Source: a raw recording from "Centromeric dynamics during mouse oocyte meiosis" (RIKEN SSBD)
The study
The collection concerns SUMO, PIAS ligases, Sgo2 and PP2A at centromeres, and centromeric cohesion, in mouse oocytes. This oocyte is Sgo2+/+ and expresses mNeonGreen-PIAS1(dn)-CENP-C: the dominant-negative C350S form of the SUMO ligase PIAS1, fused to CENP-C, which targets it to kinetochores.

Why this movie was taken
It is one of several recordings of this fusion; others in the set show mNeonGreen-CENP-C without PIAS1(dn), presumably as the control. It was not chosen for what it shows. Left: fluorescence, maximum projection of 21 planes 1.2 µm apart; green is the fusion, magenta is H2B-mCherry (chromosomes). Right: transmitted light, middle plane only. Each panel is 30 µm wide, so the whole oocyte does not fit. There are 299 frames about 1.81 min apart, 0 to 538.6 min; 90 are missing and black. The stage at the first frame is not recorded. Whole-field jumps are probably re-centring. Images are smoothed, gamma 0.8, with fixed contrast per channel; bleaching is uncorrected, so green may fade for that reason. Projection hides depth, so overlapping objects may lie in different planes.
Question the movie was meant to answer (inferred from the record): how do the chromosomes and the kinetochore-targeted fusion behave over time in an oocyte carrying dominant-negative PIAS1 at its kinetochores?

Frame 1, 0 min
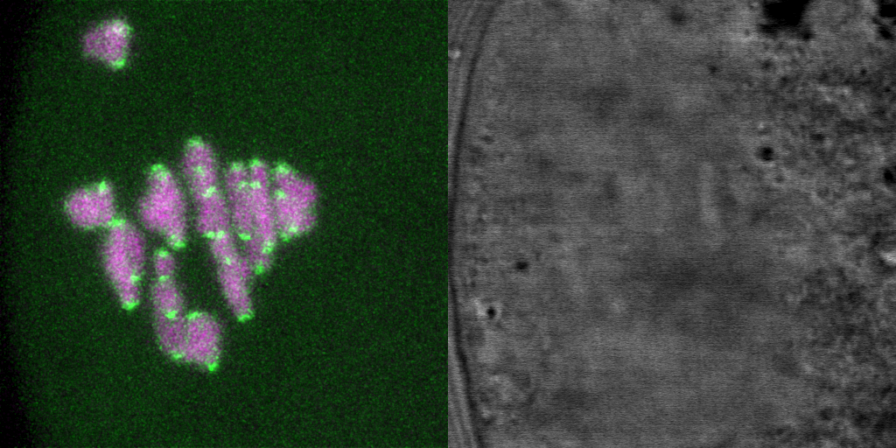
This is a mouse oocyte in meiosis I, when homologous chromosomes are held together as bivalents by crossovers and by cohesin along the sister arms. Normally, paired sister kinetochores act as one unit and each homolog attaches to an opposite pole. Separase then cleaves arm cohesin at anaphase I, while Sgo2 and PP2A protect pericentromeric cohesin so sisters stay together until meiosis II. CENP-C anchors the fusion at the inner kinetochore, bringing catalytically dead PIAS1 there. It presumably blocks local SUMO ligation, testing whether SUMO matters for centromere cohesion and chromosome behaviour.

The oocyte looks to be in prometaphase or early metaphase I. Several H2B-labelled bodies are elongated along a shared axis, with the fusion concentrated at their opposite ends, as expected of bivalents pulled by their kinetochores toward two poles. That axis runs roughly parallel to the nearby oocyte surface, and an organelle-poor zone surrounds the chromosomes, probably the spindle region. Alignment is incomplete: the bivalents are staggered, and one chromosome body lies several micrometres beyond the group, probably near or past a pole. It could be a late congresser or a consequence of the fusion; one frame cannot decide. Fewer than the expected 20 bivalents can be resolved, because some overlap in projection.

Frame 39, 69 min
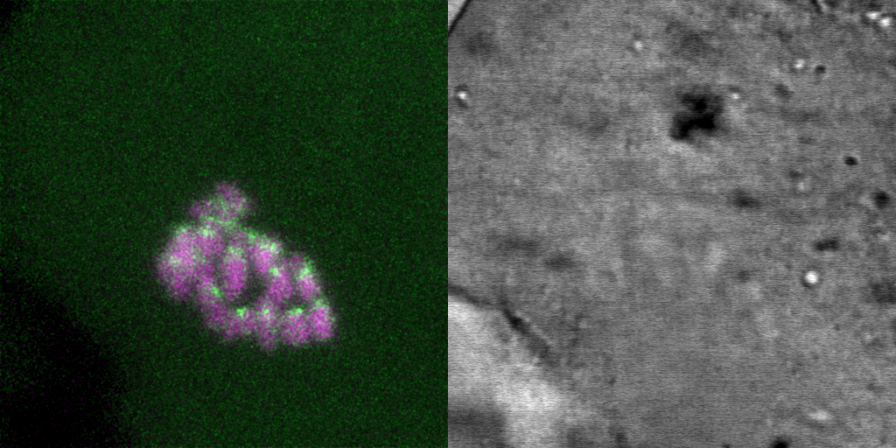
Bivalents first gather into a more orderly plate, then anaphase I pulls the homologs apart. Through 34 min the bivalents remain elongated, with PIAS1(dn)-CENP-C at opposite ends, so homologs are still linked and under spindle tension. One outlier stays apart near one pole, with foci on two sides, suggesting an unaligned bivalent; another body lies beyond the opposite side of the plate.

Between 43 and 47 min the plate splits into two sets of shorter bodies with kinetochores leading toward opposite poles, as expected when separase cuts arm cohesin. The sets' centres are about 13 µm apart by 49 min and 17 µm by 52 min, while the oocyte surface pinches inward beside the gap, as cytokinesis begins. Both outlying bodies are still visible at 43 min, so anaphase did not wait for them; in normal mouse oocytes too, rare misaligned bivalents do not prevent the division (PMC3898714). By 51 min what is probably the first outlier has opened into a ring with foci on two sides, perhaps because its arm cohesion is also being cut; its fate is unclear.

By 69 min one homolog set lies in the oocyte as a compact, ring-like group, with many foci still on the same side of their chromosomes. Weaker, blurrier foci could reflect depth or bleaching, so they do not show loss of the fusion.

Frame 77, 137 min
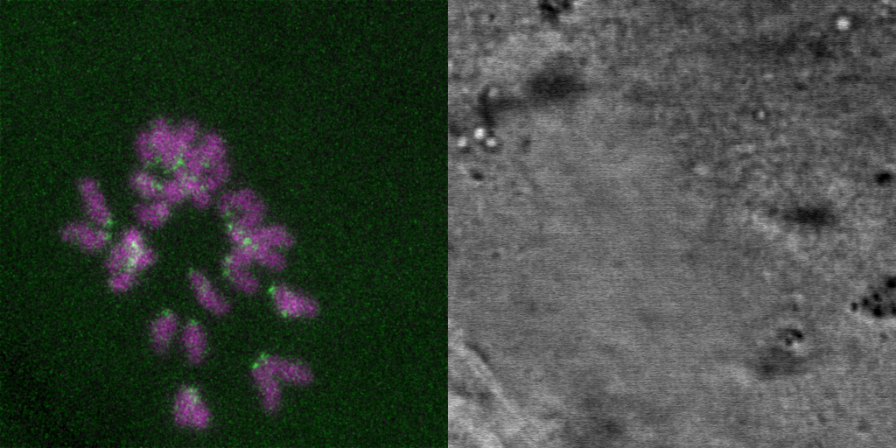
The oocyte's chromosomes, after anaphase I, have left their compact set and are dispersing, probably as a meiosis II spindle assembles. Through 103 min they stay packed in a curved, ring-like group; one chromosome stands apart at 107 min, the group has loosened by 127 min, and by 137 min many lie apart. None shows the stretched bivalent form, as expected once homologs have parted.

Some chromosomes are now V-shaped, with PIAS1(dn)-CENP-C at the vertex. This suits telocentric mouse dyads whose arms have opened after arm cohesin loss while sisters stay joined at the centromere. Several peripheral chromosomes point their kinetochores inward and arms outward, as expected if microtubules hold the kinetochores and push the arms outward.

A few isolated rods, including a side-by-side pair with foci at matching ends, have roughly half the projected size and H2B signal of the clearest V. They could be sisters that have lost centromeric cohesion, but mouse chromosomes differ severalfold in length, and small dyads seen edge-on would look similar. Wide scatter alone does not show cohesion failure: early prometaphase II could produce it too.

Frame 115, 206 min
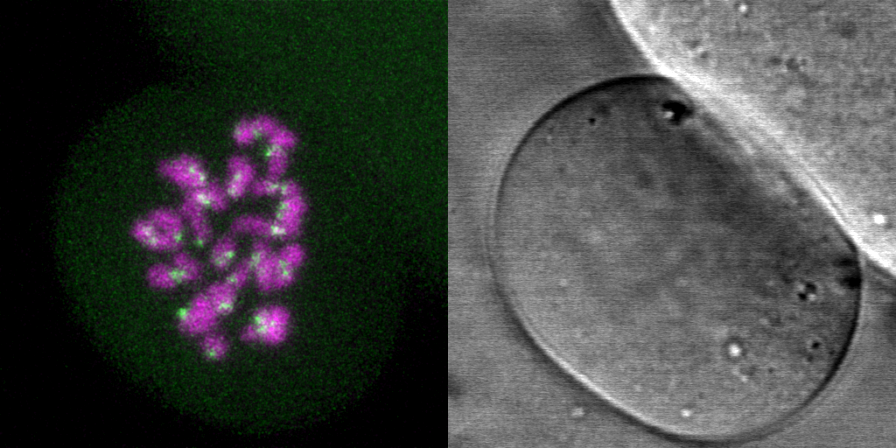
The oocyte has completed meiosis I: a first polar body, in view from about 150 min, lies against it behind a complete boundary and carries its own chromosome set, the homologs pulled away at anaphase I. The recording has drifted onto the polar body, so the chromosomes now in view are not those followed to 137 min.

At 161 min the oocyte's set is still scattered; by 183 min part of it has clustered, with several chromosomes left outside, on the side near the polar body. This suggests partial gathering on a meiosis II spindle, but the set then leaves the field, so alignment cannot be judged.

Meanwhile the polar body's compact mass loosens into separate chromosomes, perhaps as anaphase spindle remnants disassemble. Many have PIAS1(dn)-CENP-C foci paired close together between spread arms, suggesting dyads with sister centromeres still joined. A small body with what looks like a single focus could be a lone chromatid or a dyad seen end-on.

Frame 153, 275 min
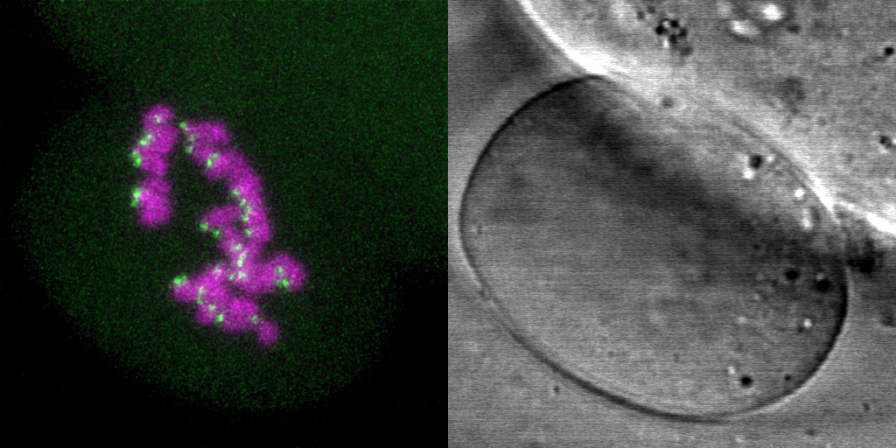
The first polar body's chromosomes gather from separate dyads into linked, curved clusters, without forming a recognisable metaphase plate. The change is gradual and mostly complete by about 233 min: between 210 and 226 min dyads on the side facing the oocyte line up into a long chain, and by 233 min a limb of chromosomes joins it to a column on the other side. By about 251 min that limb has parted, leaving a short column separate from the chain, and after that the set only adjusts slowly while individual arms become harder to tell apart.

PIAS1(dn)-CENP-C foci still lie mostly in close pairs or short rows, so there is no sign of widespread sister separation, although crowding could hide single chromatids. Many foci sit on the face of their chromosomes away from the oocyte. Bi-oriented sisters would instead have kinetochores on opposite faces, so residual microtubules may be pulling from one side, or the chromosomes may simply be sticking together. The small body now lies at the chain's end with one resolvable focus, still ambiguous.

One or two of the oocyte's own chromosomes pass near the polar body between 211 and 233 min, so some remain scattered beneath the cortex; the rest are out of view and alignment cannot be judged.

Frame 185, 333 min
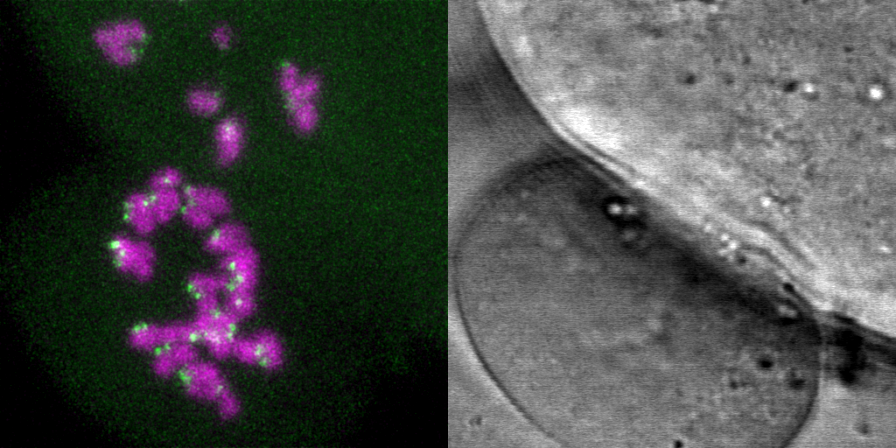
The oocyte's own chromosomes are back in view and remain scattered nearly 5 h after anaphase I, when normal mouse oocytes usually have a compact metaphase II plate. Five bodies lie apart in the oocyte cytoplasm, beyond the boundary with the polar body, so at least these are unaligned; the rest of the set may be on a plate outside the field.

Several are actively moved. Two lobed bodies come in from deeper in the oocyte from about 320 min; measured against the polar body's static set, one travels about 6 µm in 11 min. At 325–327 min it is bent, with PIAS1(dn)-CENP-C near its apex like a dyad, but by 333 min two rods about 3 µm apart lie in its place. Sisters may have lost centromeric cohesion, or two overlapping chromosomes at different depths may have drifted apart; the change in brightness along the body at 329–331 min keeps the second possible.

The two larger, lobed bodies could be dyads or overlapping chromosomes. The smaller ones show at most one clear or faint focus, making them candidate lone chromatids, though end-on dyads remain possible.

The polar body's chromosomes barely rearrange: the short column bends toward the longer chain and its lower member separates slightly. Their foci remain mostly in close pairs, with no sign of anaphase.

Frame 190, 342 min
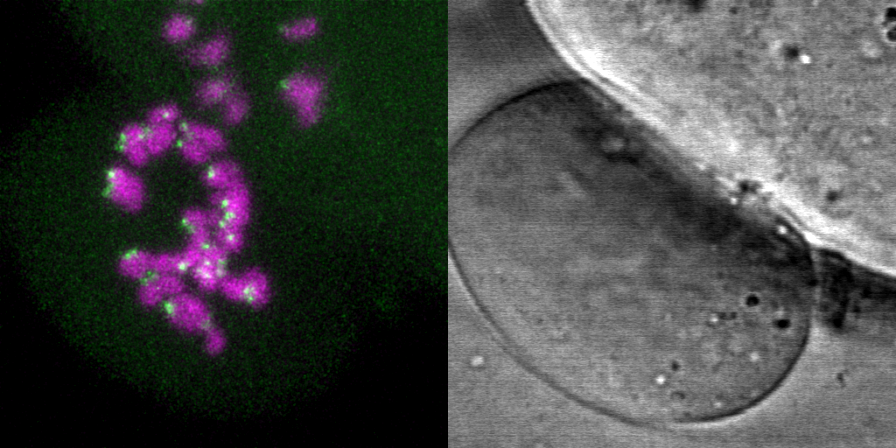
The oocyte's scattered chromosomes are still being moved, and both of its lobed bodies come apart. The one farther from the polar body resolves into two pieces within the first few minutes. The other sheds a short rod that ends about 5 µm from its remaining part, with a PIAS1(dn)-CENP-C focus near one end. Each lobed body was therefore not one firmly joined chromosome. Either loosely overlapping chromosomes drifted apart, or sisters lost centromeric cohesion. The single-focus rod makes a lone chromatid more plausible but does not prove it, because the projection cannot show whether the pieces ever touched.

Among the smaller bodies, two come together and then part, so motion is not in one shared direction, as if the kinetochores lack stable bi-oriented attachment, probably through transient microtubule pulls. No plate forms in view.

The polar body's dyads keep their arrangement and paired foci, so this movement is local to the oocyte rather than whole-field drift.

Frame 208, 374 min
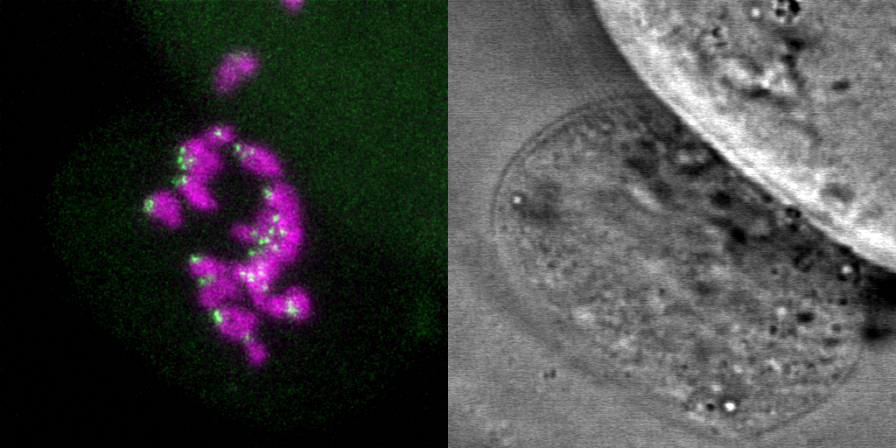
The first polar body abruptly loses membrane integrity and probably dies, as mouse first polar bodies often do. At 363 min its edge is still crisp and its cytoplasm mostly smooth; by 365 min the outline is faint and the cytoplasm coarse and granular. Its diffuse fusion signal halves between about 354 and 367 min while that in the oocyte hardly changes, as if soluble protein leaked out. Neither bleaching nor a focus shift of the transmitted image should affect one cell so selectively. PIAS1(dn)-CENP-C foci persist, consistent with a bound kinetochore pool.

Its chromosomes stay put until 363 min, then shift at the same moment. The isolated body farthest from the oocyte, bearing two groups of foci, becomes two bodies with foci about 2.5 µm apart. This could be sister separation or two overlapping dyads parting as the cell collapses; other dyads remain paired, so it is not anaphase.

In the oocyte, fewer scattered chromosomes remain in view, and still no plate is visible. Some have left the field or the imaged depth.

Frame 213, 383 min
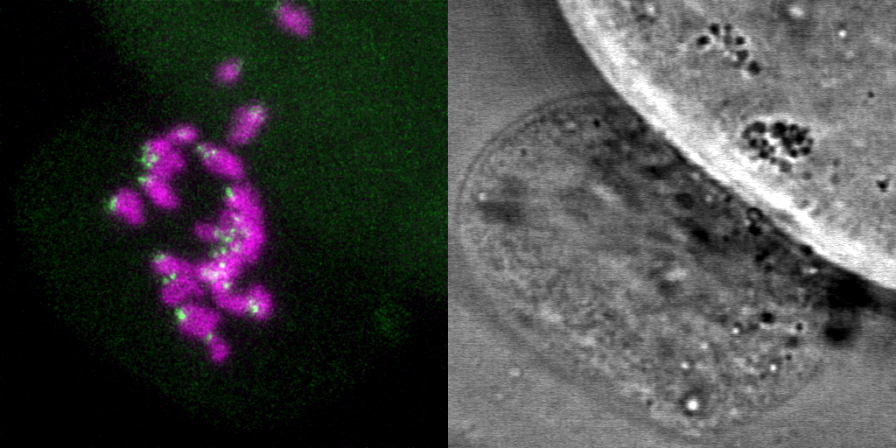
The oocyte's unaligned chromosomes are still being moved individually, about five and a half hours after anaphase I. Measured against the polar body, the lobed chromosome beneath the cortex travels roughly 5 µm along it, mostly between 376 and 381 min, then slows. A smaller one, back in view by 380 min, steps nearly 3 µm toward it and stalls, while a third barely moves. Shared cytoplasmic flow should carry neighbours together, so intermittent microtubule pulls seem likelier. However, the lobed chromosome's PIAS1(dn)-CENP-C foci lie at its inner end, not leading the motion, so local flow or pushing on the arms remains possible. No plate forms in view.

Near the cortex, a cluster of granules about 4–5 µm wide, probably lipid droplets or endolysosomal vesicles, enters the imaged plane, which may reflect organelle transport or a focus change.

The polar body's dyads hold their arrangement. Its diffuse fusion signal remains at about half its earlier level without recovering or falling further, so the membrane failure was lasting, although some fusion stays inside.

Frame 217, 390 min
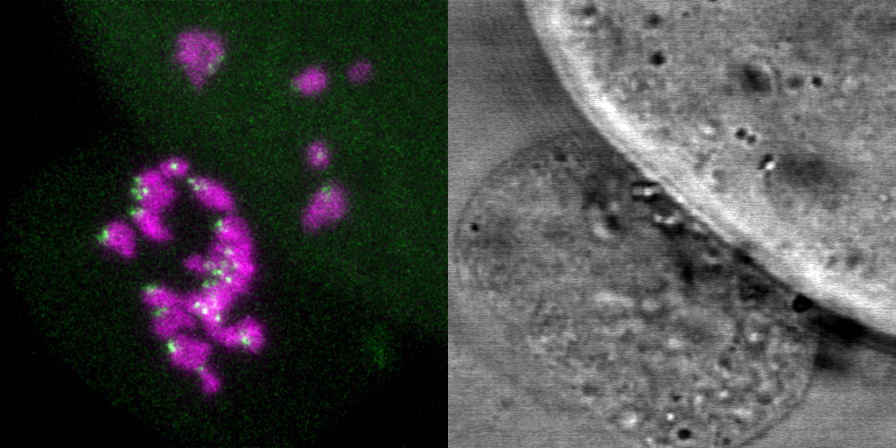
The oocyte's unaligned chromosomes are now being carried along together, which suggests movement of the surrounding cytoplasm or of the whole oocyte against its polar body. Relative to the polar body's chromosomes, the lobed chromosome and the small body next to it each travel about 7 µm in 7 min, on nearly parallel paths mostly along the cortex; another farther away moves only about 3 µm. The lobed chromosome's PIAS1(dn)-CENP-C foci do not lead, so kinetochore pulling is unlikely to be the main driver. This weakens my earlier preference for individual microtubule pulls.

The oocyte's chromosomes look stretched or doubled at 389 min while the polar body's do not, probably because they moved during the stack; this is not evidence of sister separation. The nearby granule cluster also loses focus, consistent with rotation or a focus change.

More chromosomes enter view, including a large lobed body with several foci, but still no plate. The polar body's dyads keep their arrangement.

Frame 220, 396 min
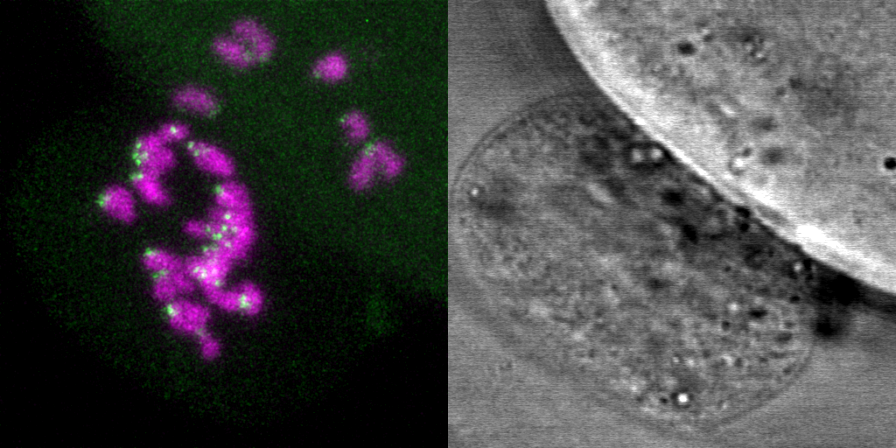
One of the oocyte's larger chromosome bodies comes apart. A piece emerges beside its tapered end at 392 min and lies about 5 µm away, just beneath the cortex, by 396 min. Both piece and former neighbour are carried about 2–3 µm along the cortex, as if by shared flow, but the piece also moves about 3 µm toward the cortex while its neighbour does not, so flow alone does not explain the split and microtubule pulling remains possible. It carries only a faint PIAS1(dn)-CENP-C signal near one end. It could be a lone chromatid, but a whole dyad that had merely overlapped the group would look similar.

The other oocyte chromosomes still drift in roughly one direction relative to the polar body, now only about 2–3 µm in 6 min. The lobed one opens into a V with foci at its vertex, favouring a dyad with joined sister centromeres and arguing against universal cohesion loss. Still no plate forms in view.

The polar body's chromosomes hold their arrangement. Its outline is visible again, but its cytoplasm stays granular and its diffuse fusion signal stays at about half its former level, so the loss of integrity was not just a focus effect.

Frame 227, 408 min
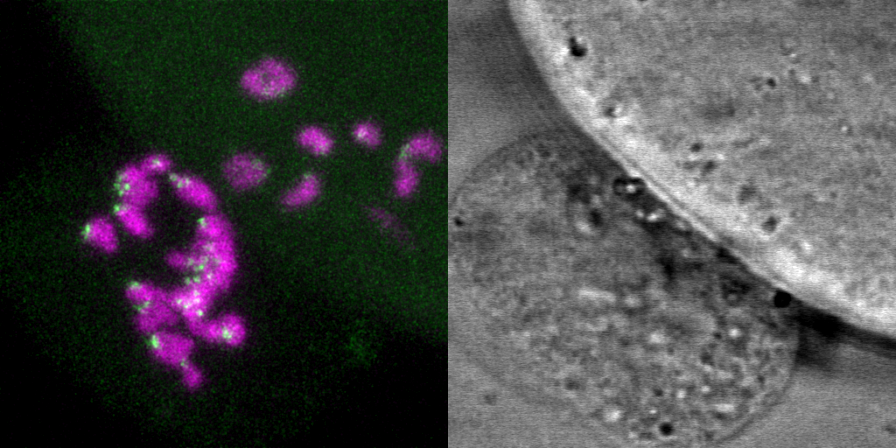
The oocyte's chromosomes stop drifting as a group and go back to moving individually, so shared flow no longer accounts for most of their motion. Relative to the polar body's set, several travel about 2.5–5.5 µm along the cortex by 401 min. The large lobed body then stalls, while one small chromosome keeps moving toward the cortex and another moves inward, away from the V-shaped dyad. Transient microtubule pulls could explain these opposed paths.

The body beneath the cortex becomes two-lobed by 401 min and is two short bodies about 4 µm apart by 405 min, a spacing they then hold. Both carry weak PIAS1(dn)-CENP-C signal. Sisters losing centromeric cohesion would look like this, but so would a second chromosome that entered the imaged depth and overlapped briefly. If both came from the piece seen at 396 min, that piece was not a lone chromatid.

The V-shaped dyad keeps its foci at the vertex, so any cohesion loss is not universal. No plate forms in view, and the polar body's chromosomes hold their arrangement.

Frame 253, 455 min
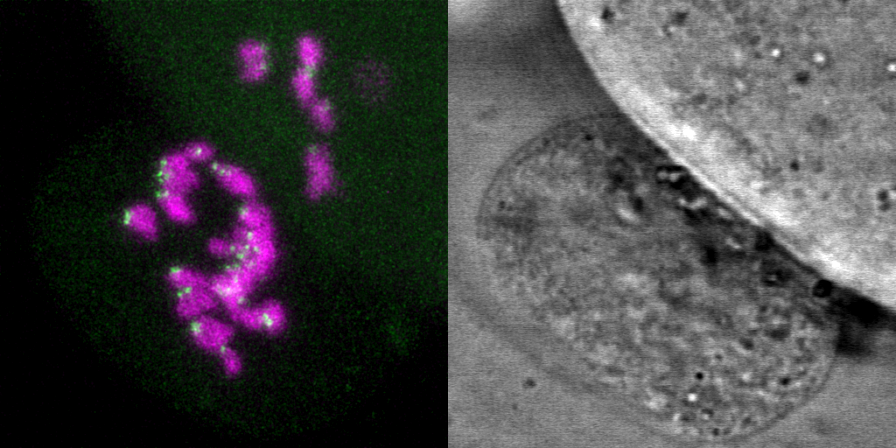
The oocyte's chromosomes keep changing places without congressing, about 6.8 h after anaphase I, and one makes a long run with its kinetochores probably leading. The large lobed body unfolds by 414 min into a chain 5–6 µm long, probably several linked or overlapping chromosomes, and leaves the field. Two rods meet end to end by about 419 min and then travel as a loose pair, still separable.

A two-lobed chromosome sits near the cortex from 425 min with PIAS1(dn)-CENP-C between its lobes, as in a dyad with sister centromeres still joined. It is one of the two short bodies that parted by 405 min, so that separation was not this dyad's sisters coming apart. Between about 441 and 450 min what is probably the same dyad moves nearly 8 µm away from the polar body, its foci first on the leading side, which suggests a microtubule pull; its neighbours move less. A V-shaped dyad with foci at its vertex, seen at 418–430 and again by 446 min, supports joined sisters too, although small single-focus rods remain possible lone chromatids.

By 455 min four or five bodies remain in view. Two or three lie nearly end to end, which is not a metaphase II plate and could be chance overlap. The polar body's dyads and paired foci hold their arrangement.

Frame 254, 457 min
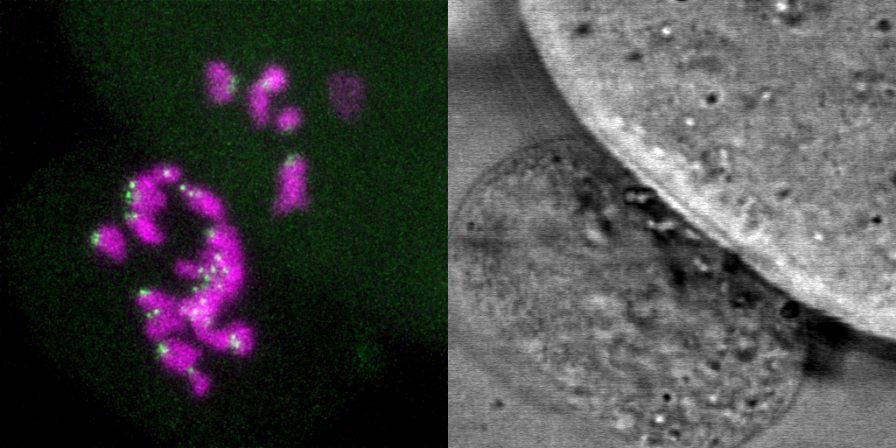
The oocyte's chromosomes are still shifting by small, separate steps rather than congressing. Once the re-centring is removed using the polar body's static set, the small end member of the near end-to-end row moves about 1 µm and now stands apart, while its former neighbour tilts the other way into one bent body. That break-up fits the chance overlap suggested at 455 min and argues against a forming plate. The chromosome nearest the polar body moves under 1 µm, and the one with its focus to one side hardly moves. Uneven motion fits weak or transient microtubule pulls, though local flow could also contribute.

The chromosome nearest the polar body now tapers toward a PIAS1(dn)-CENP-C signal and broadens at its other end, as in a telocentric dyad with open arms and joined centromeres. The separated small body shows no clear focus, so dyad or lone chromatid cannot be decided. A faint chromosome deeper in the oocyte brightens, probably entering the imaged depth.

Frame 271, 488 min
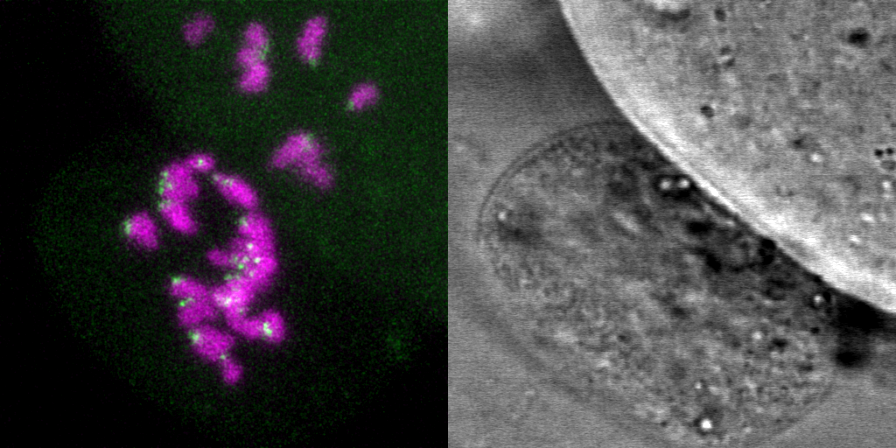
The oocyte's chromosomes still fail to congress, but one movement may be partly led by its kinetochores. The faint chromosome that entered the imaged depth travels about 5 µm toward the dyad nearest the polar body by 474 min, measured against the polar body's set. Its PIAS1(dn)-CENP-C lies on the flank turned toward that dyad's side but not squarely at the front, so a microtubule pull is possible and local flow is not excluded. The two then lie together with foci near each other, as if drawn to a shared microtubule focus, though chance overlap remains possible. The newcomer fades by 483 min, probably leaving the imaged depth.

The dyad itself opens into a V by 463 min and keeps its foci at the vertex through 488 min, so its sister centromeres stay joined while its arms spread. The bent body at 457 min separates into two pieces by 461–463 min, so it was probably overlapping chromosomes rather than one body. Other pairs form and break up without making a plate. The polar body's dyads hold their arrangement.

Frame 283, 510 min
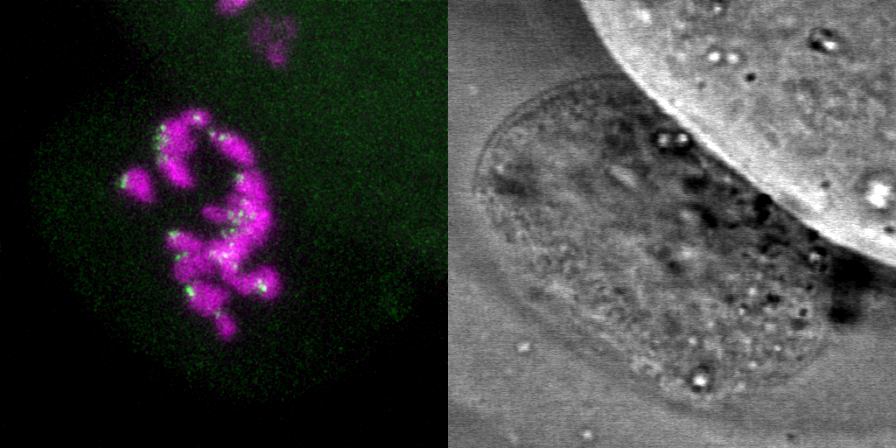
The oocyte's chromosomes are still being moved one by one without congressing, and the V-shaped dyad now moves away from the polar body with its kinetochores apparently leading. Measured against the polar body's static set, the dyad is nearly stationary until 495 min, its PIAS1(dn)-CENP-C foci at the vertex facing deeper into the oocyte. By 502 min what is probably the same dyad has moved more than 4 µm that way, then goes about 1.5 µm further by 506 min and stalls. The bodies ahead of it show no matching shift, so a microtubule pull on its kinetochores fits better than shared flow. Its arms stay joined at the foci, so its sister centromeres still hold together; it then fades, probably leaving the imaged depth.

A small neighbour moves about 4 µm by 495 min to join a loose row some 12 µm long. The row is gone by 506 min, so it was no stable plate, though re-centring has left most of the others at or beyond the field edge.

